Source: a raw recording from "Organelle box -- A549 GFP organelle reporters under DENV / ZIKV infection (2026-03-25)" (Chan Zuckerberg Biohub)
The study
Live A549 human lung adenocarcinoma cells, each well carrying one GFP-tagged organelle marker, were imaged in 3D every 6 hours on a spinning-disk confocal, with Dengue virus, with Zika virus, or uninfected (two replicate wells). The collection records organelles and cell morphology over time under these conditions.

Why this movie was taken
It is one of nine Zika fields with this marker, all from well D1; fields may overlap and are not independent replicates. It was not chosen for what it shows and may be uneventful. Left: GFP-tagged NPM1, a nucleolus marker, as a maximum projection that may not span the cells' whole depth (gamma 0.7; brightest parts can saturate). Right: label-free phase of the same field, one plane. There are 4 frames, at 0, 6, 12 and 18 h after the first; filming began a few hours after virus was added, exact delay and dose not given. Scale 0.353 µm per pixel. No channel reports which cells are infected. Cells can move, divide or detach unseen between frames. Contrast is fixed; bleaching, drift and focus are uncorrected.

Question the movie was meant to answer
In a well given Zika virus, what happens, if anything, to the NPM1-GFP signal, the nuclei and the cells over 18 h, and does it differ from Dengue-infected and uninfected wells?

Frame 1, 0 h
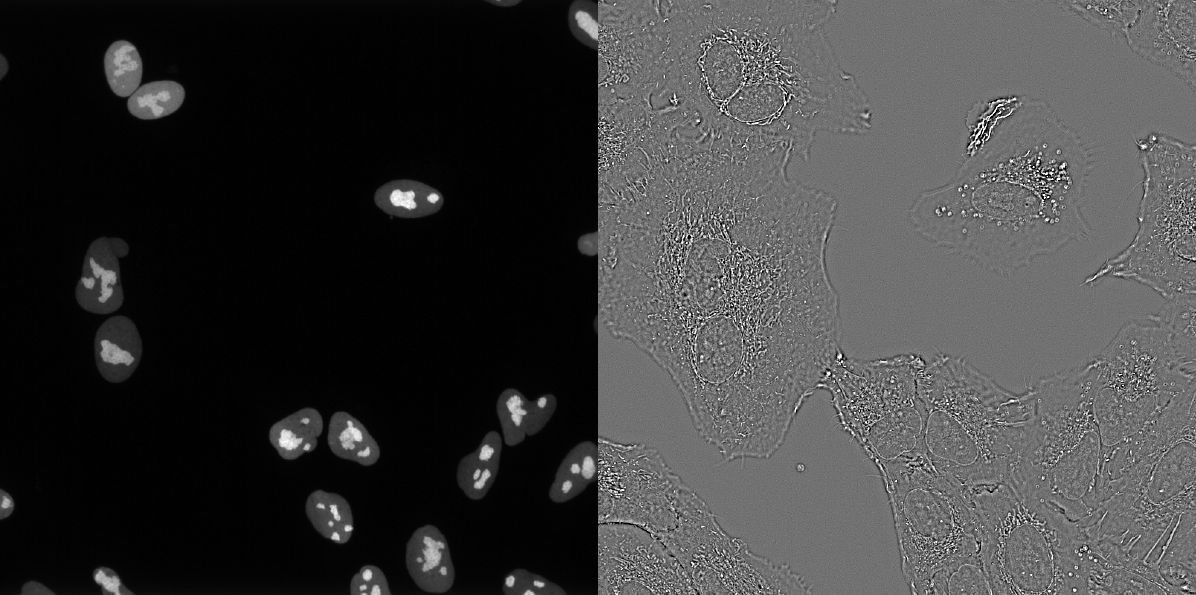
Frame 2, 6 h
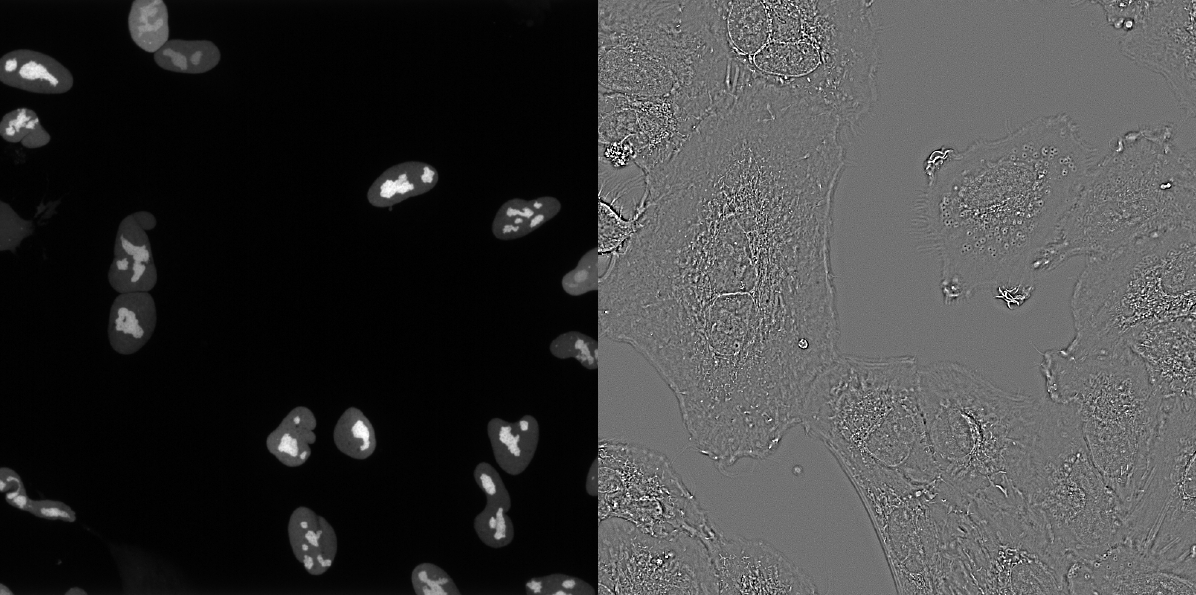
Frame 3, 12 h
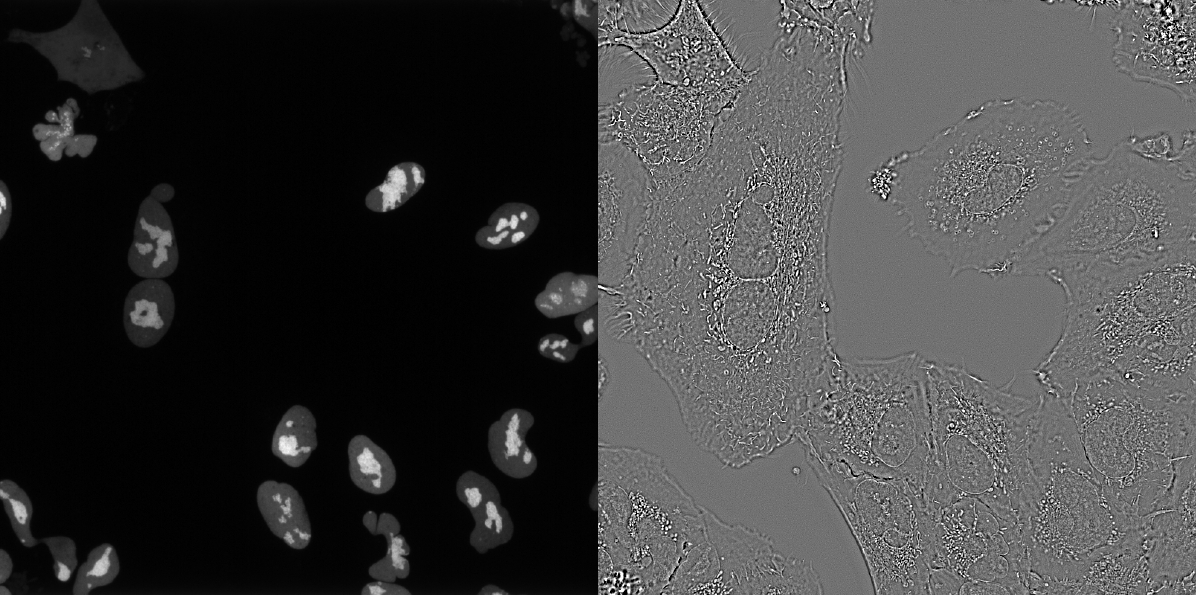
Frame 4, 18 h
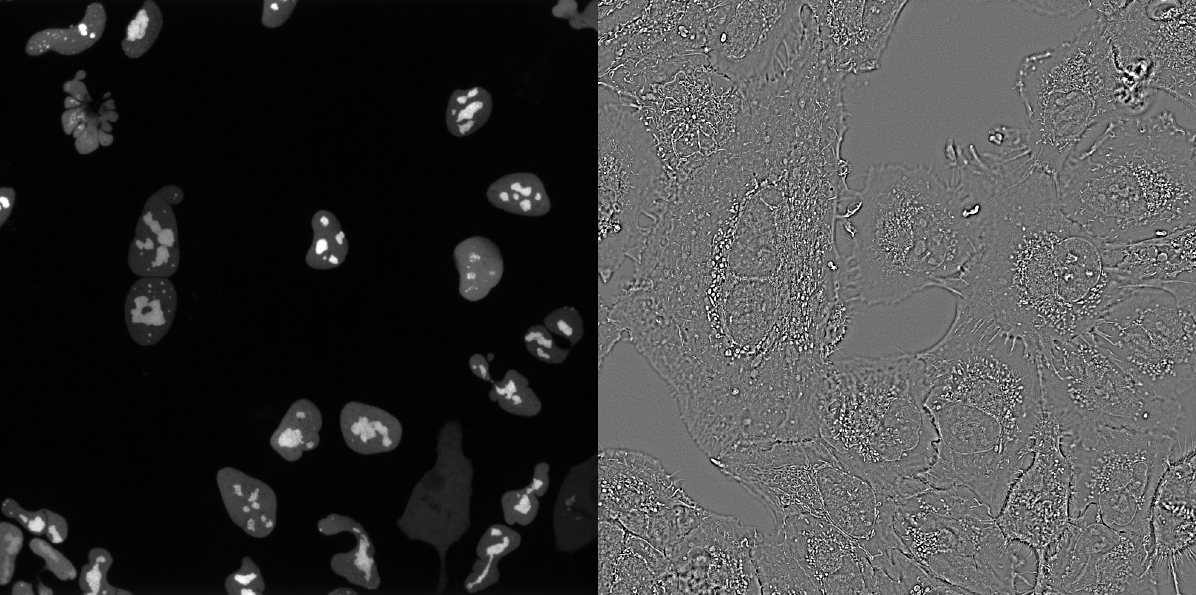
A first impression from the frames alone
A rosette of nuclear lobes around one centre, with NPM1 only as specks and weak patches, probably lasting at least 6 h. Seen: a deeply multilobed nucleus at 12 h and a rosette of small lobes around a common centre at almost the same place at 18 h. Neither frame shows a large solid nucleolus, and phase at 18 h shows granular, roughly radial texture there. Known: a normal mitotic exit rebuilds nucleoli in an hour or two, so a 6 h persistence does not fit a brief telophase. Inference: either a micronucleated nucleus after failed mitosis, with NPM1 stuck in prenucleolar-like specks, or an interphase nucleus pulled or pressed into lobes by a central microtubule or viral compartment. It combines extreme lobing with nucleolar dispersal, whereas other lobed nuclei keep nucleoli. Cell identity across the gap is probable, not proven.

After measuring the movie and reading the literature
Flower-shaped nucleus loses its nucleolus in Zika well
In a dish of lung cells given Zika virus, one nucleus probably changed within six hours from a simple shape with a normal nucleolus into a many-lobed flower with its nucleolar protein in specks and weak patches, and a nucleus like this, very likely the same one, was still there six hours later; whether the virus caused it is untested.

The tests that would settle the cause could not be run: there is no infection marker, no DNA or lamin stain, no z-stack and nothing between 6 and 12 h. The image tests that could be run did not show a central compartment. So the finding is a real nuclear shape with an open cause, in one cell.

Seen: in the upper left, a nucleus is deeply lobed at 12 h and a flower around a granular centre at 18 h. Solidity falls from 0.76 to 0.68. Deep concavities number 5 at 12 h and 4 to 7 at 18 h depending on threshold. Neighbours keep bright nucleoli in the same frames, so bleaching, focus and display do not explain it. Projection could make connected lobes look separate, but not invent the whole shape.

Probably the same cell at 6 h is a two-lobed nucleus with a solid nucleolus, cut by the image edge. If so, the very bright fraction fell from 21% to 2% to 0.6% while total NPM1 stayed similar: redistribution, not loss. Pale nuclei with a low bright-signal fraction are common elsewhere, including uninfected wells; it is the combination with lobing that is rare, convincing in 0 of 5 other movies.

Two origins are nearly tied. In the first (about 45%), an interphase infected cell is indented from its centre. Zika is known to build a ring-like compartment organised by the centrosome and bend nuclei, and to strip NPM1 from nucleoli in neural cells. Irregular nuclei at 18 h are 32 of 61 in three Zika fields, 7 of 20 in Dengue, 4 of 32 uninfected, but from single infected wells. Against it, the radial score was only 97th percentile and cleft granularity ranked 7 of 45.

In the second (about 40%), mitosis failed in the unseen gap; Zika also causes multipolar spindles in HeLa cells. The cell has almost no cytoplasmic NPM1 haze (1%), which excludes only a very recent division: uninfected nuclei that look recently divided have about 2%. Growth of lobing from 12 to 18 h, where an uninfected lobed pair smoothed out, leans mildly against a normal exit but not a failed one.

The nearest paper opened is PMC8699624. What remains new is the many-lobed form with NPM1 dispersal in one live cell, and a limited literature search did not find it. No wider claim is made for Zika-infected cells.

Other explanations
1. Failed or slipped mitosis between 6 and 12 h, giving a multilobed or micronucleated nucleus with stalled nucleolar rebuilding, about 40%. For: extreme lobing with separate pieces in projection, total NPM1 not halved, specks, no sister seen, hidden 6 h gap; ZIKV causes multipolar spindles in HeLa; haze does not rule it out. Against: lobing grows; an uninfected lobed pair that looks recently divided already had bright nucleoli (bright-signal fraction 0.68 in the one measured) and was smoother 6 h later.
2. Dying-cell nuclear budding, about 10%. For: fragment-like lobes. Against: cell stays spread, NPM1 total steady.
3. Different cells at 12 and 18 h, about 5%. Against: similar area (2012, 2143 px), brightness and rare shape; for: moved more than the neighbour pair.
4. Projection or overlap artefact of the whole rosette, under 3%. The shape and specks are sharp beside neighbours in focus, but projection can make connected lobes look separate or hide nucleolar material outside its depth.

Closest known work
Nearest opened: PMC8699624: ZIKV toroidal viroplasm organised by the centrosome; nucleus typically concave, bean-shaped; similar viroplasms with DENV, later. Same: nucleus bent by a central compartment. Differs: one concavity, SNB19 cells; no NPM1 in the passages read.
PMC5709411 (opened): ZIKV lowers nucleolar NPM1; 11% of MR766-infected rat NPC cultures anucleolar. Differs: fixed neural cells; no rosette in passages read.
PMC5303270 (opened): extra centriolar foci and multipolar spindles with ZIKV; similar phenotypes with DENV. Supports rival 1; no rosette in passages read.
PMC7354628 (opened): kidney-shaped nuclei, nuclear extrusion sites, NS3-lamin association, nuclear pore damage.
PMC13517270 (opened): ZIKV replication compartments around the centrosome, toroidal 96%.
PMC13288479 (opened, no matching passage; abstract): replication vesicles cluster on one side of the A549 nucleus.
PMC4350100 (abstract only): microtubule defects at telophase cause nuclear lobulation, uninfected.
Left as new: many-lobed shape together with NPM1 dispersal, in one live cell over time.

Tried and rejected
Radial score for an aster: synthetic control worked, target unexceptional. Cleft granularity: target 1.32, rank 7 of 45; Zika median 1.06, Dengue 1.13, uninfected 0.95 (3 nuclei) (no independent positive control). Cytoplasmic haze as a mitosis test: finds visible hazy cells (0.19-0.26) but recently divided-looking uninfected nuclei score 0.016-0.024, so my first use of it was too strong. Largest nucleolus fraction alone: not specific. Bleaching, focus, scaling: rejected. Zika-only claim: rejected, lobing also in Dengue. Two literature searches, on mitotic slippage and lobed nuclei, were refused at the limit, so the check is incomplete.

